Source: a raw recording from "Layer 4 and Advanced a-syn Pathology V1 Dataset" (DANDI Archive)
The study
Alpha-synuclein preformed fibrils, which seed Lewy-like aggregates, were injected into mouse primary visual cortex (V1), and neuronal calcium was imaged there in living mice: layer 4 in Scnn1a-Cre:GCaMP8s mice at 3-6 months, and Thy1-jRGECO1a mice at 11-13 months.

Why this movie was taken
One of many recordings following activity at the late stage; not chosen for its content and may be uneventful. Live Thy1-jRGECO1a mouse 1235, V1, 11 months after injection; whether it got fibrils or was a control is not stated. Two-photon imaging of jRGECO1a, a red calcium indicator in excitatory neurons that brightens when they fire; it does not label aggregates. The run is labelled DG, read as drifting gratings; stimulus times are not stored. Left: fluorescence, fixed contrast. Right: same field, dF/F above each pixel's 30th percentile in this clip, 0% black to +42% white; fine speckle is noise, embossed edges are tissue motion. Clip 0-59.6 s, 150 frames 0.4 s apart, each averaging 4 raw frames (10 Hz; raw 418-1017 of 1500), rigidly aligned (shifts up to 1 px) and smoothed in time and space, so brief events are blurred. Bleaching uncorrected. Scale not recorded; view may be rotated or mirrored.

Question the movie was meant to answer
Do any cells or other parts of this V1 field change in calcium signal during the visual stimulation run, and if so where, when and how strongly?

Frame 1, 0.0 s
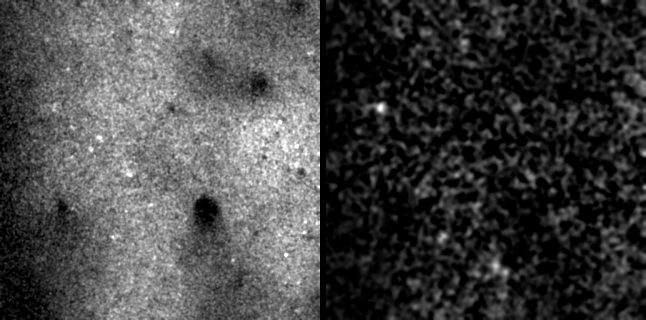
This patch of primary visual cortex is a mesh of excitatory axons, dendrites and cell bodies expressing jRGECO1a. When a neuron fires, calcium enters through voltage-gated channels, binds the indicator and brightens it, and the signal fades as pumps clear the calcium. In healthy V1, drifting gratings drive mainly the neurons tuned to the orientation and direction shown, so responses should be sparse and repeated. The run asks whether such activity appears at this late stage, when fibril-seeded alpha-synuclein could have altered synapses or excitability; whether this mouse received fibrils is not stated.

At the start, the tissue is mostly quiet. Diffuse fluorescence with few distinct cell bodies suggests that neuropil, the tangle of fine processes, dominates this plane. The dark round gaps are probably blood vessels, which contain no indicator, with shading from vessels above. The small steady bright grains could be indicator-filled processes, indicator trapped in lysosomes, or age-related lipofuscin; they cannot be read as aggregates.

One compact site, away from the large vessels, stands clearly above its own baseline, probably calcium in a small cell body or process. A weaker, more diffuse rise lies below the largest vessel. The close-up region shows only noise-level speckle. With no stimulus times, neither rise can be called visually evoked.

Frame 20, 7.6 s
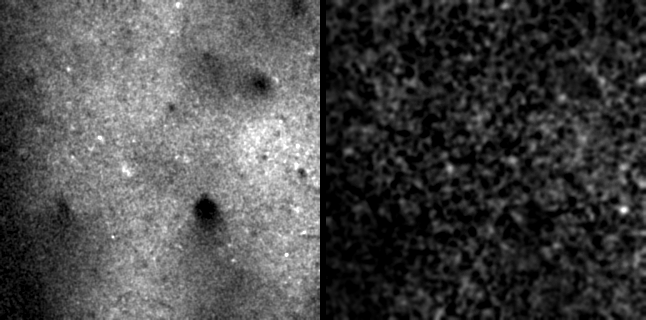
The excitatory neuropil swings together: its fluorescence peaks at 2.8 s, drops about 15% to its lowest at 4.4 s, stays low to 6.0 s, then peaks again at 7.2 s and is already easing by 7.6 s. Distant regions move together while the vessels and steady grains keep their places. Shared calcium entry, from common synaptic drive or arousal, therefore fits better than tissue leaving focus, although changing blood volume could contribute.

Against the quiet neuropil a small neuron near the right edge brightens by about a fifth at 5.6-6.0 s and declines by 7.6 s. Its signal fills a rounded outline around a darker centre. That is expected of a cell body, because jRGECO1a carries a nuclear export sequence and stays in the cytoplasm (PMC4846379). A neighbour follows, peaking at 7.2 s.

The site below the largest vessel, lit at the start, brightens again at 5.6-6.4 s, also in a rounded body, and is gone by 7.6 s. Repeated firing of one cell explains this well. Without stimulus times, none can be tied to the gratings.

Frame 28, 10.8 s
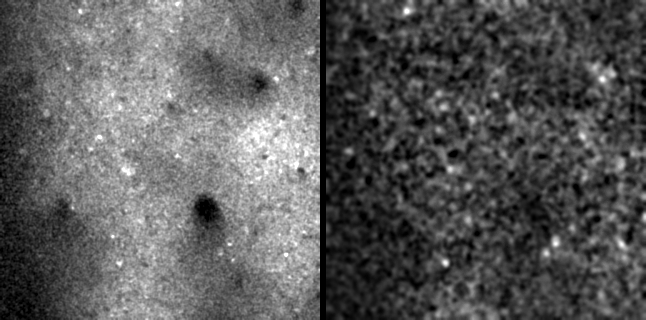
The excitatory neuropil reaches a shallow low at 8.4 s, then brightens steadily by about 10% to its highest level so far at 10.8 s, with the lower right leading from 8.8 s. This is probably shared synaptic drive or arousal lifting calcium in many processes. The brain does slide sideways by a tiny fraction of a capillary's width as the dip ends, but it then holds almost still while the neuropil keeps brightening, so movement does not pace the rise.

Individual structures fire ahead of the neuropil's high point. One above the largest vessel builds from 8.8 s, peaks at 9.6-10.0 s and has faded by 10.8 s. Two near the lower corner, beyond that vessel, peak at 9.6 s and fade over the next second. They are probably small cell bodies or thick dendrites admitting calcium and clearing it, and their near-simultaneous rise suggests shared input. The pair beside the upper vessel, brightest at 10.4 s and still bright at 10.8 s, is less certain because it borders a vessel edge.

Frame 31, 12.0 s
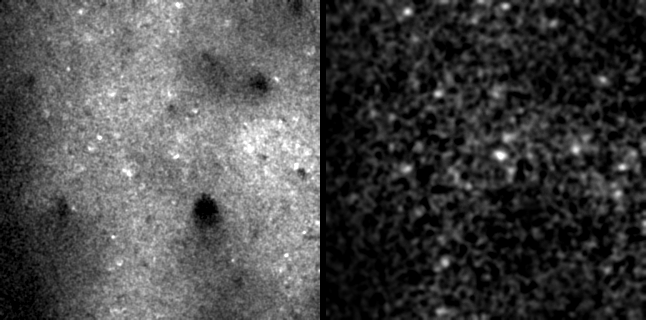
The excitatory neuropil peaks at 11.2 s and loses about half of its rise by 12.0 s, while one structure above and slightly left of the largest vessel brightens against that trend. It is the same structure that was active at 9.2-10.0 s: after a pause it stands out again at 11.6 s and reaches the top of the dF/F range at 12.0 s. A small steady grain marks it throughout and the material around the grain brightens, so a second burst of calcium entry in one cell body or thick dendrite fits better than a new grain drifting into view.

Another structure left of the small central vessel is also strong at 11.6 s and weaker at 12.0 s. The pair just beyond the largest vessel fades in turn, one by 11.2 s and the other by 11.6 s, and within the bright patch one of two neighbours fades as the other holds. The brain slips slightly sideways around 11.6 s, so signals along vessel edges deserve caution. That slip is far smaller than any of these structures and cannot account for them.

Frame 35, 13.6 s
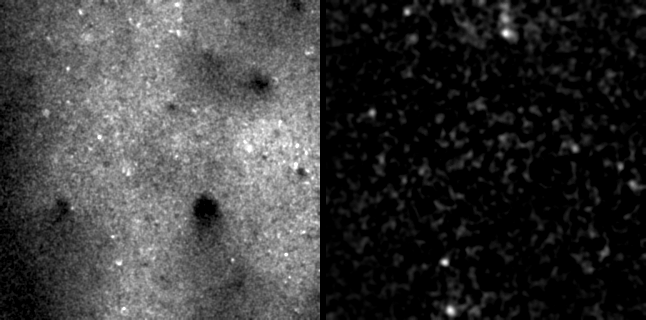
The excitatory neuropil sinks by 13.6 s to its lowest since the deep trough at 4-6 s, and the active structure above the largest vessel quietens too. It stays near its maximum through 12.4 s, weakens at 12.8 s and is almost gone by 13.2 s. In Thy1-jRGECO1a mice the indicator's signal halves in about 0.1-0.2 s after a response (PMC6181368), so the long plateau probably means continued firing and the fall its end, allowing for the smoothing. A neighbour inside the bright patch peaks at 12.4-12.8 s, partly drawn out like a stretch of dendrite, then also fades.

Other structures take over as the field dims. One near the upper edge and one near the lower edge rise from 12.8 s and are strong at 13.2-13.6 s, while another in the lower field, weakly raised since about 10 s, strengthens again. The tissue holds nearly still from 12.4 s onward, so this exchange is better read as different cells or processes firing in turn than as a change of focal plane.

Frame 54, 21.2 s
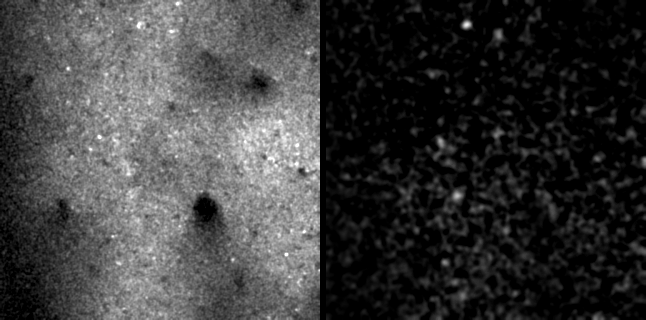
The excitatory neuropil keeps swinging together, with a small peak at 14.8 s, a low at 16.8 s, a larger peak at 18.8 s that is strongest in the upper left, and another low at 20.8 s. Together with 11.2 s these peaks lie about 4 s apart, a pace that could come from repeated gratings or from arousal; the missing stimulus times leave this open.

A small cell near the upper edge fires twice. It stands out at 17.2-18.4 s, returns to baseline by 20.0 s, then brightens at the same place at 21.2 s.

The grain left of centre becomes a crescent around a dark centre at 14.8-17.2 s and again at 19.2-20.0 s, shrinking back to a point by 21.2 s. Its bright spot stays in place while the cytoplasm beside it fills, as calcium entry in a small cell body would look when jRGECO1a is excluded from the nucleus. The steady spot is probably indicator held in a lysosome. A further site on the lower margin of the bright patch peaks at 18.0 s. Of the sites lit at 13.6 s, the last near the lower edge fades after about 15 s.

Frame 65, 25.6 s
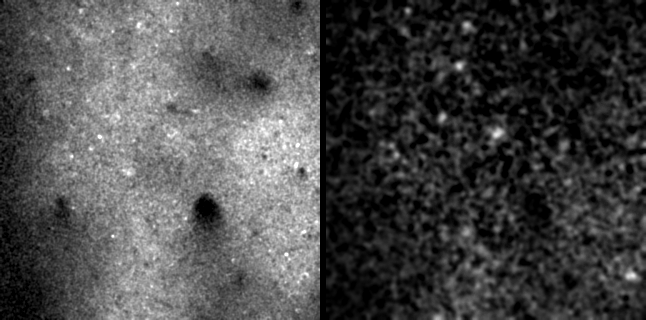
The excitatory neuropil peaks again at 22.8 s, about 4 s after the last peak, dips at 24.4 s and is rising by 25.6 s, most strongly to the right of and below the largest vessel. The repeat strengthens the case for a slow shared drive to this circuit.

Single cells stand out from it. A compact body at the upper edge, beside the one described last time, appears at 23.2 s, holds at 23.6 s and is gone by 24.0 s, a brief calcium rise. The crescent of the small cell left of centre fills again at 22.8-23.2 s, so these two may share input. The earlier upper-edge cell has faded by 22.4 s and returns weakly at 25.2-25.6 s. The right-edge neuron brightens modestly at 24.4-25.2 s.

At 25.6 s a body just beneath the small central vessel is newly bright, with its signal arranged around a darker centre like cytoplasm around a nucleus, and another small site lights near the lower right. Nothing joins these cells by a visible path.

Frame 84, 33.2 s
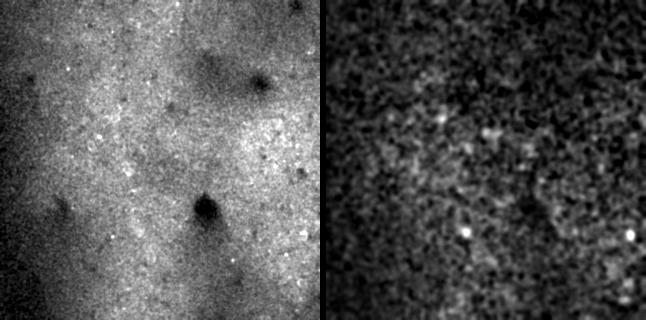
The excitatory neuropil peaks at 26.4 s, then settles near its middle level with only small ripples until about 32 s, and brightens broadly to 33.2 s. It does not fall silent, so the earlier 4 s pacing lapses here. A slight sideways slip of the brain near 29 s leaves the neuropil almost unchanged, which shows how little such movement alters the shared signal.

Neurons remain active through this level stretch. A body at the lower-right edge, close to the site lit at 25.6 s, reaches the top of the range at 28.0-28.4 s and is gone by 29.6 s. The right-edge neuron that fired at 5.6-6.0 s comes on by 31.2 s, holds at nearly a fifth above baseline, then climbs to about a third at 33.2 s, filling its rounded outline around a dark centre. Two seconds of raised calcium suggest continued firing, because this indicator clears quickly.

A body below and left of the largest vessel and the one beneath the small central vessel brighten together at 26.0 s and again at 32.8-33.2 s, the former reaching the top of the range. Repeated pairing points to shared input.

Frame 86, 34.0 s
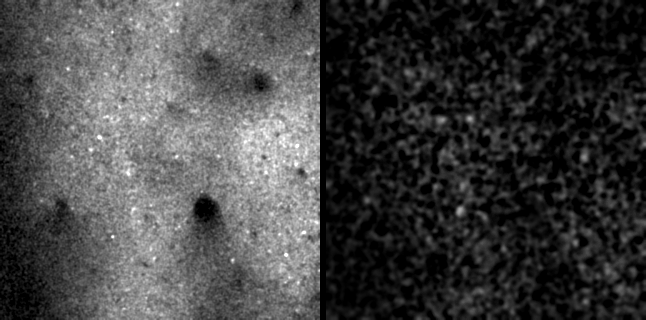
The excitatory neuropil loses most of its latest rise within 0.8 s, returning to its middle level by 34.0 s without reaching its floor. Shared drive ending is enough to explain this, because jRGECO1a in Thy1 mice halves its signal in about 0.1-0.2 s after a response (PMC6181368), and vessels and grains elsewhere keep their outlines.

The body below and left of the largest vessel and the right-edge neuron switch off together: both are still strong but falling at 33.6 s and back near baseline at 34.0 s. The right-edge cell shrinks from a filled outline to the small bright grain it shows at rest, as expected when its cytoplasm dims and a calcium-insensitive grain remains. Their joint decline with the neuropil suggests that a common input to these cells and processes has ended. A different small structure just above the first body is now weakly raised, so activity is sparse but not absent.

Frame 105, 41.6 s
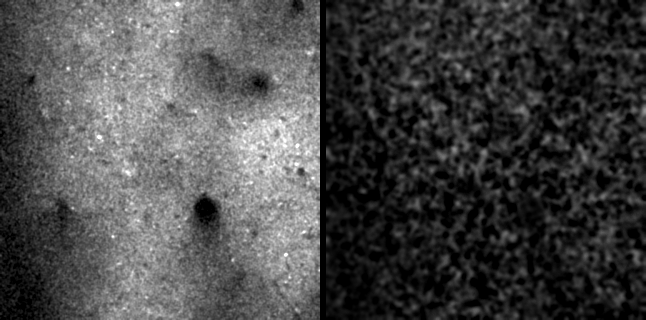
The excitatory neuropil falls to its floor by 36.0-36.4 s, then recovers in steps: weakly by 37.6 s, to a modest peak at 38.4 s, favouring the upper field at 39.2 s and the lower right at 40.4 s while dim overall, and rising again by 41.6 s, most in the upper field. Inputs reaching parts of the circuit at different strengths could do this. The vessels do not shift or tilt enough to explain it.

Two known cells fire again. The right-edge neuron brightens by about an eighth at 36.0-36.4 s while the surrounding neuropil is silent, so its calcium does not simply follow the shared signal. At 37.6 s the body just beneath the small central vessel, active at 26.0 and 33.2 s, brightens strongly, with a weaker extension that may be a dendrite, and fades within about a second. A small upper-edge structure rises alongside it. By 41.6 s only diffuse neuropil signal remains.

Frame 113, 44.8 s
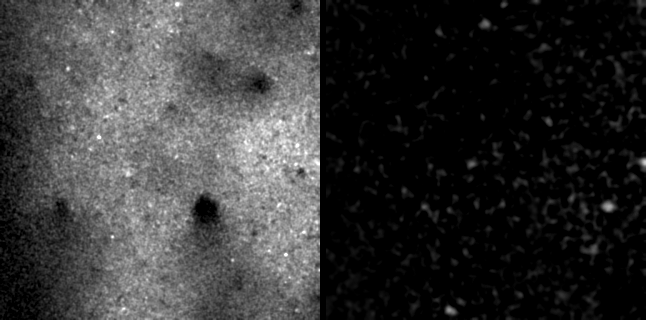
The excitatory neuropil comes down from its broad rise at 41.6-42.0 s, falling by 42.8 s and sitting near its floor from 43.2 to 44.8 s. Calcium clearance after shared input ends is fast enough to account for this, and vessels and grains keep their places as it dims.

Against this quiet field a structure within the bright patch rises at 43.2-43.6 s and is gone by 44.4 s, a brief calcium event. From 44.4 s a small neuron to the right of the largest vessel comes on and strengthens by 44.8 s, its signal curving around a dark centre like cytoplasm around a nucleus. Weaker sites appear at the right, lower and upper edges at about the same time. Firing confined to a few scattered cells while the neuropil is low is what sparse cortical activity looks like. The near-coincidence of four sites hints at shared input, but is too little to establish it.

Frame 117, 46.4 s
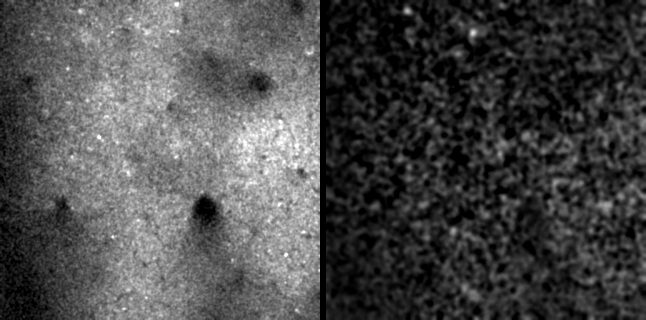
One small neuron to the right of the largest vessel fires through the end of the silence. It strengthens to about 30% above baseline at 45.6 s, stays bright at 46.0 s, then sinks into the rising background by 46.4 s. Its signal forms a ring around a dark centre, which is indicator-filled cytoplasm around a nucleus. Staying up for about two seconds implies continued firing, because the indicator itself clears within a fraction of a second. The weaker edge sites from 44.8 s fade by 45.6 s, so the four were not one common burst.

The neuropil then recovers from near silence, first to the right of and below the largest vessel at 46.0 s and across nearly the whole field by 46.4 s, with the upper left trailing. Synaptic drive recruiting processes in this order is the better reading, since the vessels neither shift nor tilt measurably. Two upper-edge structures are bright in both signals at 46.4 s, so some local cells join the shared rise.

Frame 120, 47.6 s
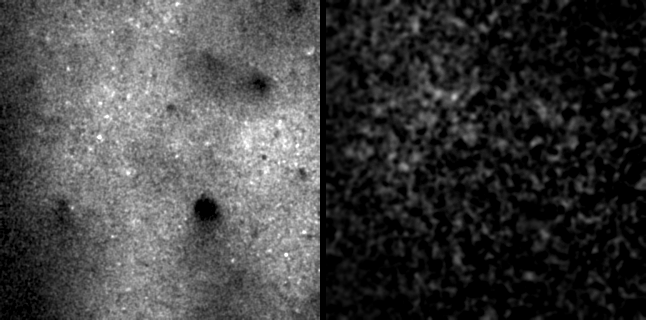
The excitatory neuropil peaks at 46.8 s and then quietens unevenly: the lower and right parts fall through 47.2 s and are low by 47.6 s, while the upper left stays raised. The same lower-right part led the rise, so the upper left appears to follow the rest of the circuit with a delay, as if shared drive arrives and ends there later. The four quarters of the field keep the same slight displacement, which argues against tilting tissue.

Within the part that stays raised, a structure left of the small central vessel brightens at 46.8 s, peaks at 47.2 s and weakens by 47.6 s. It was also strong at 11.6 s, so this is probably the same cell or dendrite firing again. A neighbour to its right is as bright or brighter by 47.6 s, over a visible grain. Two sites above the largest vessel hold through 47.2 s and then fade, and the upper-edge structures from 46.4 s are lost by 47.2 s.

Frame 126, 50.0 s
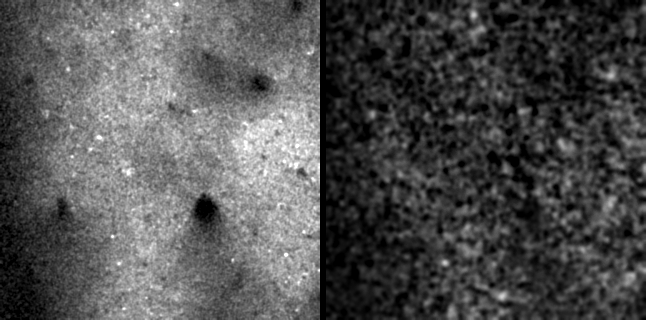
The excitatory neuropil finishes its dimming at a shallow low around 48.4-48.8 s, below its middle level but well above its floor, then recovers from the lower right at 49.2-49.6 s and brightens across most of the field by 50.0 s. A second rise from the same side supports drive that reaches this part of the circuit first. Vessels and grains stay in place as it builds, so a calcium rise is more likely than movement.

A short structure at the upper edge is raised from 48.0 to about 49.2 s and matches an elongated grain in fluorescence. It is probably a length of dendrite or a cell body admitting calcium. A lower-right structure is up briefly around 48.4 s. A lower-edge site, at the place that was active at 13.6 s, is raised from 48.8 s before a neighbour strengthens by 50.0 s. These small signals scatter over the field and precede the shared rise, so they are separate from it.

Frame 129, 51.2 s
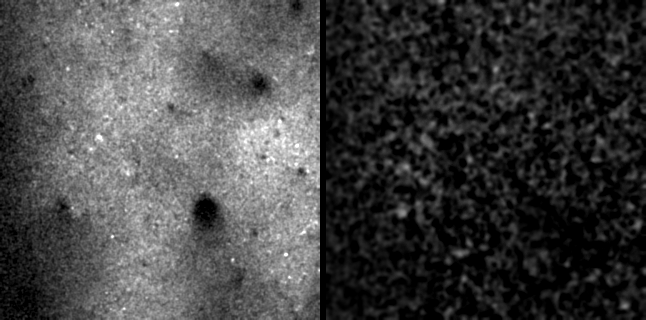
The excitatory neuropil completes the clip's highest shared rise so far, about 10% above its median at 50.4 s, strongest toward the right. It remains high at 50.8 s, with the lower field already weaker, and drops to its middle level by 51.2 s, lowest to the right of and below the largest vessel. Most of the fall takes only 0.4 s. That pace is well within reach of jRGECO1a in Thy1 mice, whose signal halves in about 0.1-0.2 s after a response (PMC6181368), so the end of shared firing is a sufficient cause. The vessels do not move measurably, and the lower right again leads both the rise and the fall.

A small structure at the upper edge is strong at 50.0-50.8 s and gone by 51.2 s. The ring-shaped neuron to the right of the largest vessel and a site in the bright patch are raised through 50.4 s and then merge into the background. A weak new grain at 51.2 s borders the left-margin vessel, so it may be an edge effect.

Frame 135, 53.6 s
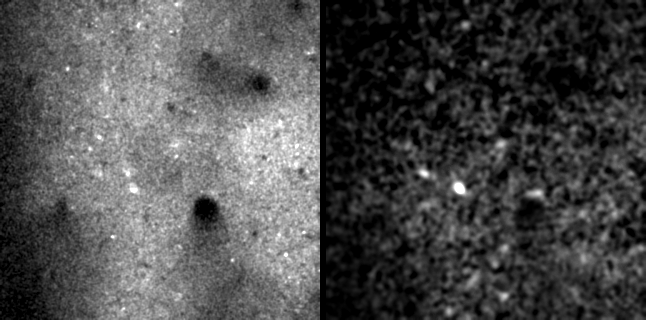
The excitatory neuropil reaches its floor by 51.6-52.0 s and stays nearly silent through 52.4 s, then recovers from the lower half at 53.2 s and across most of the field by 53.6 s. This again fits shared drive returning to the lower circuit first. A bright rim above the largest vessel accompanies the rise and could be its wall shifting slightly, but the wider field holds still.

A neuron left of and slightly above that vessel gives one of the clip's strongest signals. It is quiet at 52.8 s, bright at 53.2 s and at the top of the dF/F range by 53.6 s, roughly 60% above its quiet level. In fluorescence a rounded, cell-body-sized outline fills where only a faint grain lay. It sits in an otherwise steady neighbourhood and was weakly raised at 32.8-33.2 s, so local calcium entry during firing is the best explanation.

A structure in the bright patch, curved beside a small vessel, rises during the silence at 52.4-52.8 s and is gone by 53.6 s, a separate brief event.

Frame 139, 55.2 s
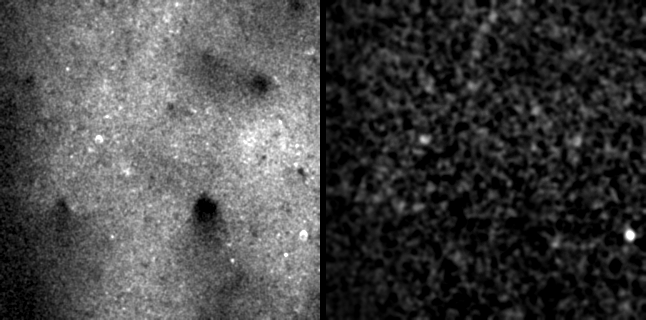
The neuron left of and slightly above the largest vessel completes its calcium transient: it holds at maximum through 54.0 s, weakens at 54.4 s and is gone by 54.8 s. Its outline empties as it dims, which is what cytoplasm losing calcium does, so the disappearance does not require a change of focus.

The neuropil stays high through 54.4 s, strongest toward the right, and is falling through its middle level at 55.2 s. As it falls, the right-edge neuron fires. It is about a fifth above baseline at 54.8 s and a third above at 55.2 s, the top of the dF/F range. Its signal fills an oval outline, about two-fifths as wide as the largest vessel, around a dark centre. A bright grain just beside it keeps the same size and contrast, so the focal plane has not changed there. The oval is best read as a neuron's cell body with indicator excluded from its nucleus. The small cell left of centre fills its crescent at the same time, so both may share input. Fluorescence cannot identify pathology in either.

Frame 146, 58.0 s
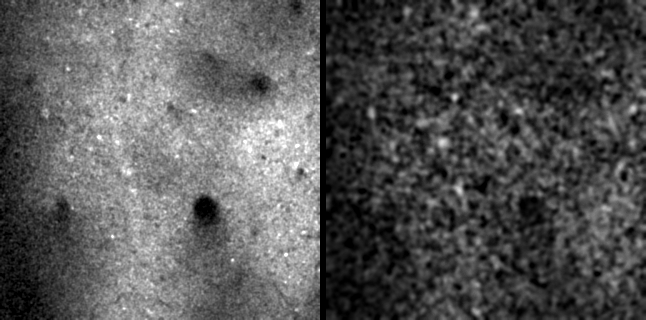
The right-edge neuron keeps its calcium high while the surrounding excitatory neuropil falls silent, the clip's clearest departure from the shared fluctuation. It is a third above baseline at 55.2-55.6 s and still about 29% above at 56.0 s, when the neuropil reaches its floor. It then declines through 56.4 and 56.8 s and is lost in the background by 57.2 s. The tail lasts longer than the indicator's own decay, so firing probably tapers off. This same cell body was active at 5.6-6.4, 31.2-33.6 and 36.0-36.4 s, sometimes with the neuropil high and sometimes with it at its floor. It therefore follows its own drive. The grain beside it is unchanged throughout, which rules out a local change of focus as the main cause.

The neuropil then recovers, first along the lower edge and lower right at 56.8-57.2 s, then broadly to a peak at 58.0 s, about 4 s after the last one. Scattered small structures brighten with it, among them the neuron that fired at 53.6 s, so cells and neuropil appear to share part of this input.

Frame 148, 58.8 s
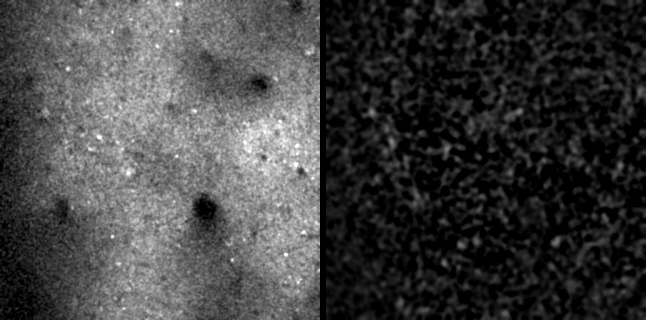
The excitatory neuropil loses its shared brightness again, falling partway by 58.4 s and to about its middle level by 58.8 s. The lower right, the first and strongest region to recover, also loses the most. It falls from the brightest part of the field at 58.0 s to no brighter than the rest by 58.8 s, while the upper left gives up its signal more slowly. That repeats the order of the last two falls but one, and suggests drive that starts and stops earlier in the lower right. Vessels and grains keep their places, so movement is not needed to explain the decline.

The small signals end separately. The neuron left of and slightly above the largest vessel and another above that vessel are weak or gone by 58.4 s. A structure beside the small central vessel and another toward the left margin persist to 58.4 s and weaken by 58.8 s. Different cells or dendrites clearing calcium at different times would produce this. The rim beside the right-edge vessel fades too and may be the vessel edge itself.

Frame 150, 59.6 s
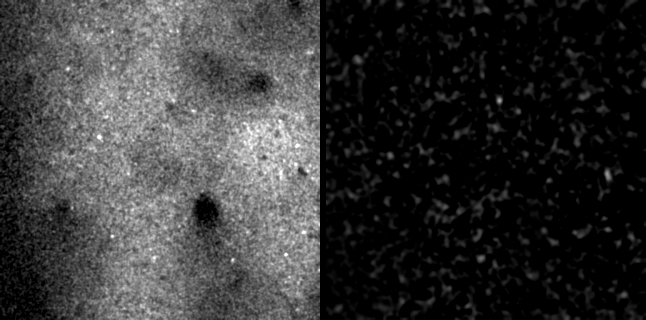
The excitatory neuropil completes its loss of shared signal, reaching its floor by 59.2 s and staying there at 59.6 s. Clearance of calcium after shared input ends is enough to explain the fall, because vessels and steady grains elsewhere keep their outlines.

Two compact sites stand out against this silence at 59.6 s, one just above the small central vessel and one at the lower margin of the bright patch, where fluorescence shows a faint short streak. Either could be calcium entering a cell body or dendrite. Each appears only in the last frame, which is smoothed less and so is noisier, and neither decay nor persistence can test it.

The clip thus ends as it began, with sparse, brief activity in single cells on a neuropil signal that rises and falls together. The right-edge neuron at 55.2-56.0 s remains the strongest case. No visual response, and no effect of alpha-synuclein, can be established here.

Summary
Excitatory neurons in this V1 patch carry jRGECO1a, which brightens as firing admits calcium and dims as calcium is cleared. Two kinds of activity appear.

The neuropil rises and falls together, between about 12% below and 10% above its median, with peaks near 2.8, 7.2, 11.2, 14.8, 18.8, 22.8, 26.4, 33.2, 38.4, 42, 46.8, 50.4, 54 and 58 s and lows near its displayed floor at 4.4, 16.8, 36, 44-45, 52, 56 and 59.2 s. That floor is each pixel's 30th percentile, so it does not prove that neurons stopped firing. Vessels and grains keep nearly the same arrangement when bright and when dim, and the small sideways slips of the brain do not follow the swings. Bright grains change only about half as much as the neuropil, which argues against changing illumination. Shared calcium entry is therefore the most likely cause. Changes in blood volume and small axial movements are not fully excluded.

Single structures also fire, mostly for about a second. Several are small cell bodies: their signal fills a rounded outline around a dark centre, as expected for an indicator kept out of the nucleus (PMC4846379). Some fire repeatedly. No signal spreads along a recognisable axon or dendrite.

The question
Yes for calcium change, no for visual response. The neuropil changes across the whole field. The strongest single cell lies near the right edge, active at 5.6-6.4, 31.2-33.6, 36.0-36.4 and 55.2-56.0 s, by up to about a third. Its last episode outlasts the neuropil's fall to its floor, while a bright grain beside it stays unchanged. Other clear cells lie left of and slightly above the largest vessel (53.2-54.0 s, about 60%), to the right of that vessel (44.4-46.4 s, about 30%), beneath the small central vessel (26.0, 33.2 and 37.6 s), above the largest vessel (9.2-10.0 and 11.6-12.8 s) and left of centre (14.8-17.2, 19.2-20.0, 22.8 and 55.2 s). Small dim sites remain uncertain. Without stimulus times nothing can be called visually evoked, and with no group label nothing can be attributed to alpha-synuclein.

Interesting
1. The neuropil peaks lie roughly 4 s apart from 2.8 to 26.4 s and from 46.8 to 58 s, with an irregular stretch between. In this clip the 0.25 Hz component is not distinguishable from chance. Three of four other grating runs from this dataset, two of them from this mouse, have their main peak at 0.24-0.25 Hz; the fourth and one spontaneous run do not. Gratings repeating every 4 s could explain this, and neuropil in healthy V1 does respond strongly to gratings (PMC5519560), but the timing did not line up convincingly between runs. Confidence is low to moderate. Stimulus, pupil and running records would settle it.

2. The right-edge neuron fires both with the neuropil high (33.2 s) and with it at its floor (5.6 and 56.0 s). Confidence is high that this is local calcium in one cell body. Whether it prefers a grating direction needs the stimulus record.

3. The steady bright grains, often sitting on one side of a cell that fills when it fires, are probably jRGECO1a trapped in lysosomes, which is known in these mice (PMC6181368) and responds weakly. Lipofuscin is an alternative. Confidence is moderate; spectral imaging and staining for lysosomes and phosphorylated alpha-synuclein would test it.

4. In the last 15 s the lower right tends to lead the upper left by about 0.3 s. It could be spreading synaptic drive or a delay in blood volume. Confidence is low; faster imaging over a larger field would tell.

